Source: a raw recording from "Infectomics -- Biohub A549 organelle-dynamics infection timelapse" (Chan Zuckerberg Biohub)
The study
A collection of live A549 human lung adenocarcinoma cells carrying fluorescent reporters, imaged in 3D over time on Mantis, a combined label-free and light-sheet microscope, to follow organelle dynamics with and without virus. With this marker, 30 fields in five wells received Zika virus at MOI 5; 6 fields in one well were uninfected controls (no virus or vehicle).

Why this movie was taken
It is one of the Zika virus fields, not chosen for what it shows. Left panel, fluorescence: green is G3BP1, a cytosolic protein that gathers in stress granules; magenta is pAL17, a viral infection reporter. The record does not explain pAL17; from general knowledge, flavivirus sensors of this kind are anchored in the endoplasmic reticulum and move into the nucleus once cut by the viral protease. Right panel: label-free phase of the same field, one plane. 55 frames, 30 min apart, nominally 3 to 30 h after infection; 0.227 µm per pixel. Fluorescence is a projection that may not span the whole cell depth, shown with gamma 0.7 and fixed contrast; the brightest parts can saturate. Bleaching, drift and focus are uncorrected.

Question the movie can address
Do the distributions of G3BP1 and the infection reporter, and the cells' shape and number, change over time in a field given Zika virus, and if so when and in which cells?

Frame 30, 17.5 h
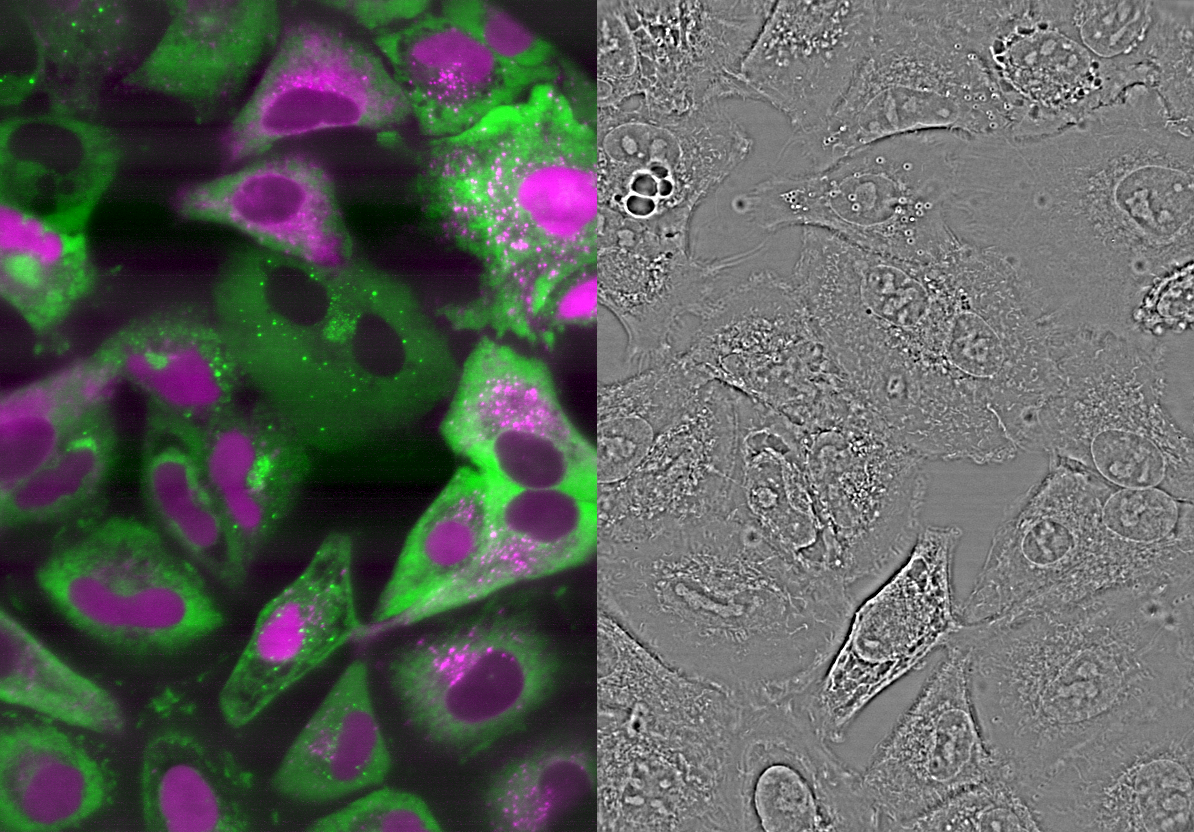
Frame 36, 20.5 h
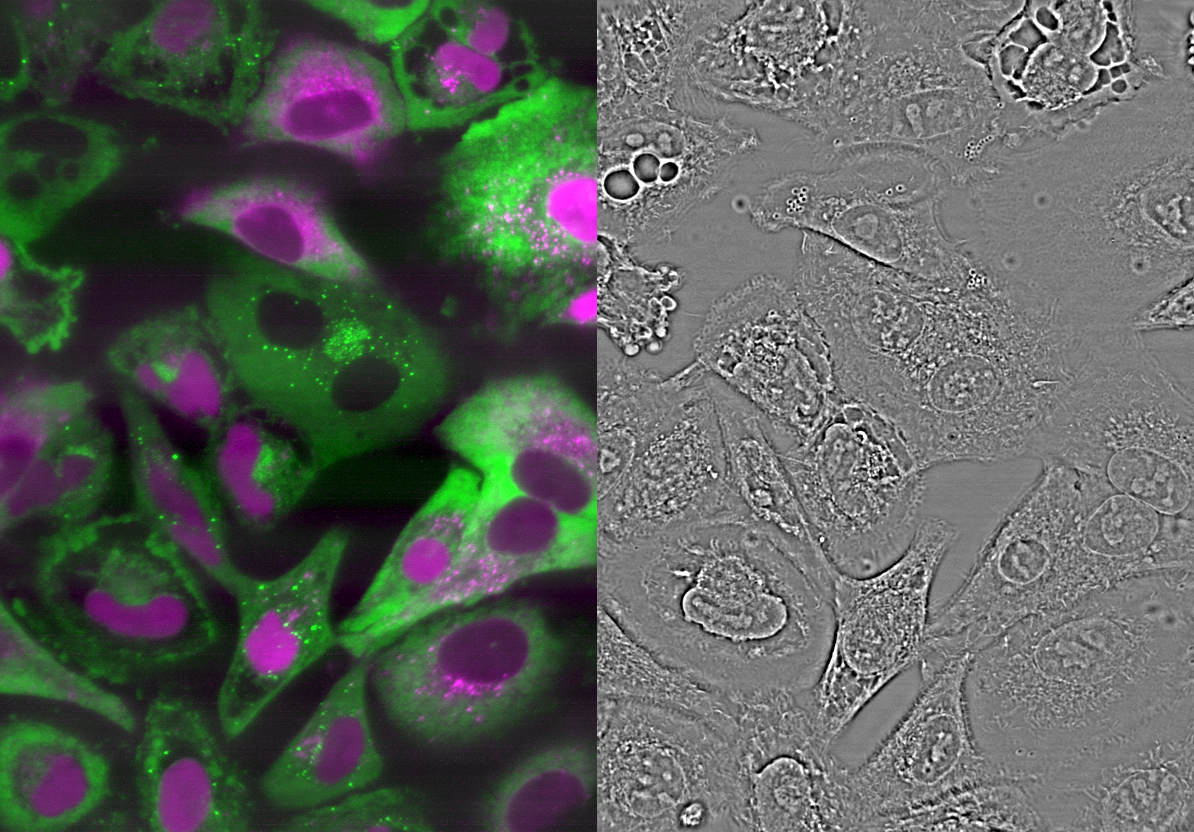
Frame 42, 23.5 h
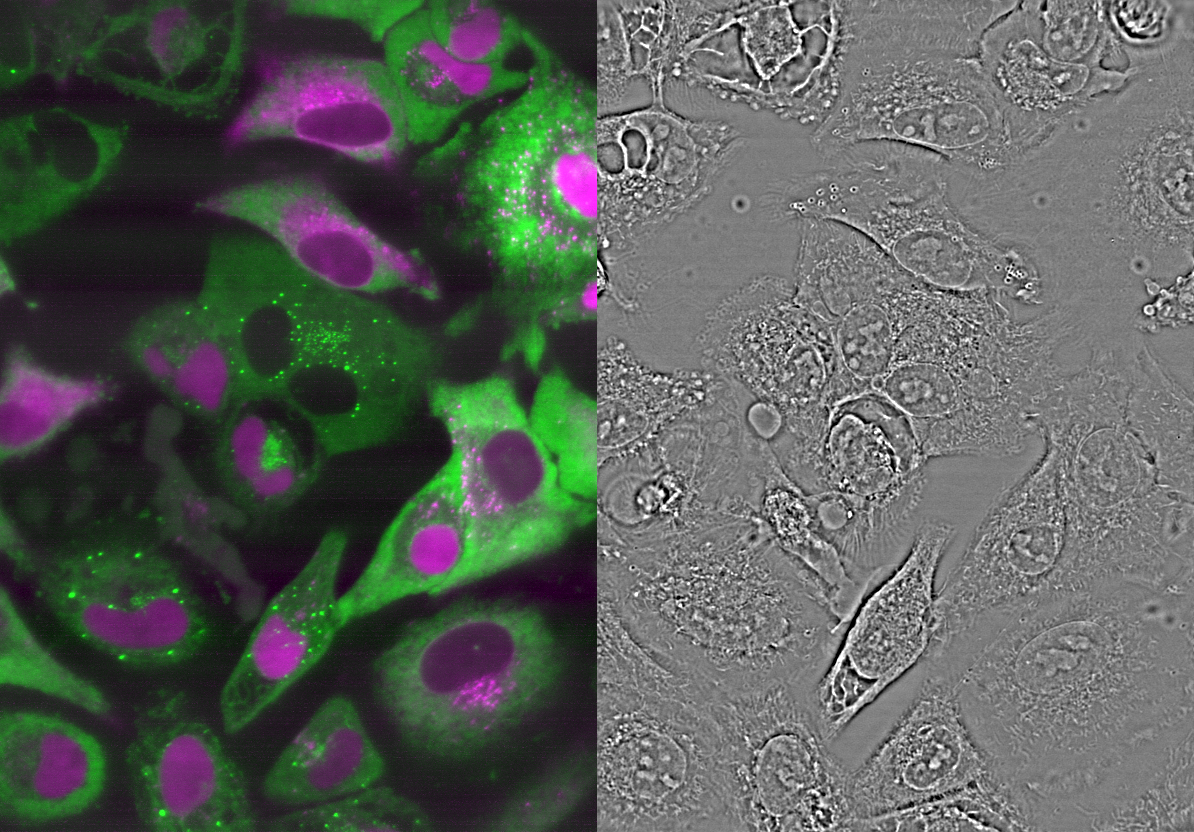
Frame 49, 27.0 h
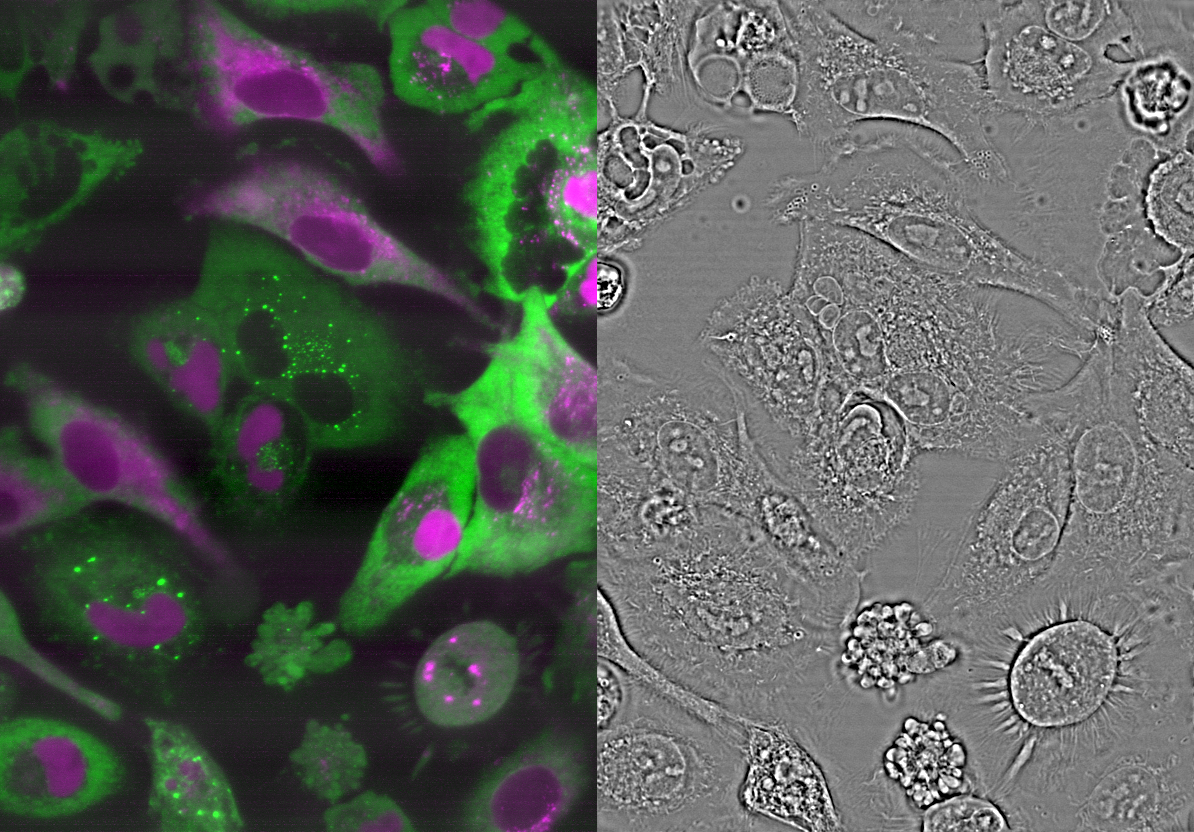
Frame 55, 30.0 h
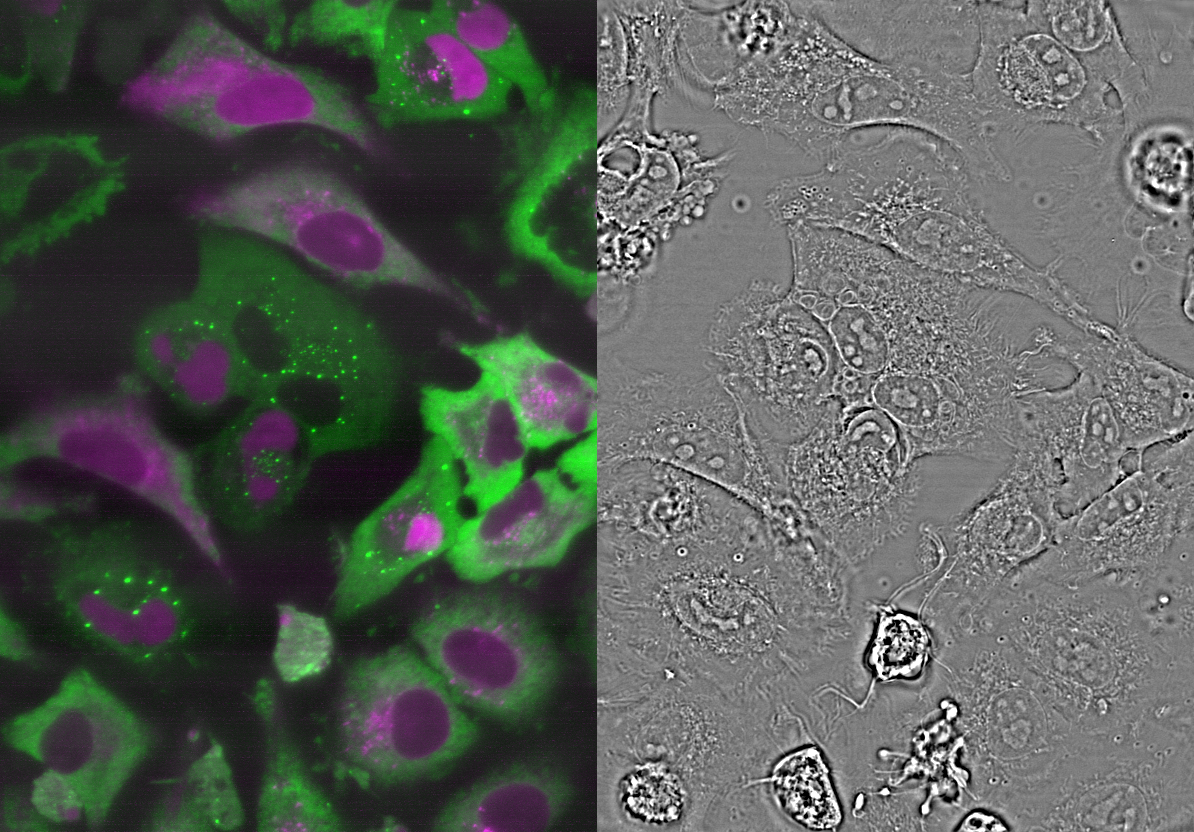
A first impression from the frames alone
The first stressed cell becomes a rounded body with a crescent clear space, nested in its neighbour: possible cell-in-cell event or giant vacuole. Frames: from about 19.5-20.5 h a G3BP1-poor crescent opens around this cell's body. By 22-23.5 h the cell looks round, bounded by a thin G3BP1 rim, with concentric curved ridges in phase. The binucleate cell's cytoplasm borders it above and to the right until 30.0 h. Its nucleus is C-shaped or bilobed around a G3BP1 patch throughout. Inference: either the binucleate cell is wrapping around or partly engulfing an infected neighbour, or one large crescent vacuole is pushing the cell's own cytoplasm aside. Entosis-like uptake of an infected living cell would be a route for spread or clearance that the background does not mention.

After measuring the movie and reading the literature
Crescent is probably the infected cell's own vacuoles
One cell that looked as if its neighbour was swallowing it is more likely a Zika-infected cell whose own fluid-filled vacuoles have merged into a crescent, but only a side-on view of the raw 3D data could settle it.

The test that would decide this, a section through the original 3D stack, cannot be run on these projections. What follows concerns one cell.

The change itself is real. Beside the binucleate neighbour sits a reporter-positive, so probably infected, cell with a curved nucleus around a G3BP1 patch. From about 20 h a zone without G3BP1 opens on its upper right; its measured area rises from 0 at 18 h to about 60 µm² at 26 h, with ridges at the same place in phase. The later fall is not reliable. Projection could blur the depth order of the two cells, but hardly produce six hours of growth in both channels.

The first reader left two meanings open: the neighbour is wrapping round the cell, or the cell's own vacuole is pushing its cytoplasm aside. The second is favoured, at about 80%. As the crescent opens it is crossed by thin strands of cytoplasm. At its lower end, where only bare background lies beyond, a rim is present in 5 of 5 frames profiled; in 2 of those the zone inside is clearly dark. A wider rim measure does not help, since it was as high before the crescent. On the neighbour's side rim and neighbour cannot be separated, so a gap between the cells remains possible. The neighbour covers about a third of the outline by eye, and the opposite margin stays spread with fibres.

Six other zoomed reporter-positive cells, in 4 of 4 Zika movies, have dark peripheral zones; those in B5 and D5 are weak. The 2 control movies lacked this in sampled frames, except one cell with lobed dark spaces at 3 h. All controls come from one well, so infection as the cause is plausible rather than tested. Complete engulfment was seen in 0 of 5 other movies; one B5 cell lay snugly between neighbours and was gone later.

Vacuolation of Zika-infected cells is known: the nearest paper opened reports it in muscle cells, and another shows swollen ER in glioblastoma cells. One-sided clustering of replication vesicles is reported in A549. That these vacuoles are ER is inference. The record mentions none of this.

What is left is modest. Vacuoles cleared in 2 of 6 other cells that persisted, against 2 lost, 1 unchanged and 1 not followed. The crescent is best filed as an unusual shape of a known effect.

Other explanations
1. A fluid-filled gap between the two cells, about 10%. For: the crescent is as dim as background (about 20-30 grey), lies at the contact, and on the neighbour side the rim cannot be told from the neighbour's cytoplasm. Against: strands inside, and the rim at -15 degrees over open background.
2. Partial wrapping or entosis by the binucleate cell, about 6%. For: its cytoplasm hugs the upper-right curve to 30 h; overlap in depth cannot be excluded. Against: only about a third of the outline by eye, no visible progress, spread free margin with fibres.
3. Focus or projection artefact, about 4%. For: the projection may not span the cell. Against: growth over 6 h, ridges in phase at the same place, neighbour still sharp.

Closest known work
Nearest opened: PMC7508361 (passages). Same: strong vacuolation with nuclear alterations in Zika-infected human cells. Differs: primary myoblasts, electron microscopy at 48 h, no time-lapse or G3BP1. What is left as new is only the crescent shape in one live A549 cell.
PMC8435300 (passages): swollen ER forms large vacuole-like compartments in infected glioblastoma cells; EM, no time-lapse.
PMC13288479 (passages): in A549, Zika replication vesicles cluster on one side of the nucleus in an aggresome-like cage. It may relate to the body in the nuclear notch; no vacuoles or nuclear-notch G3BP1 body in the passages read.
PMC5470047, Monel et al. 2017, on massive vacuolization and paraptosis-like death: not in the open collection; known from its title and citation in a check.
PMC11059358 (entosis review; not opened): search abstracts gave no entosis in Zika infection.

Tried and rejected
The wide free-side rim measure was dropped as proof of ownership: it was as high before the crescent opened. The late decrease of dark area was dropped as proof of closure. Engulfment was tested with the unrolled outline and is disfavoured, not excluded. Contact fraction and movie counts are by eye on chosen frames; there was no automatic or blinded count. PMC13517270 was searched for nuclear indentation: no match.

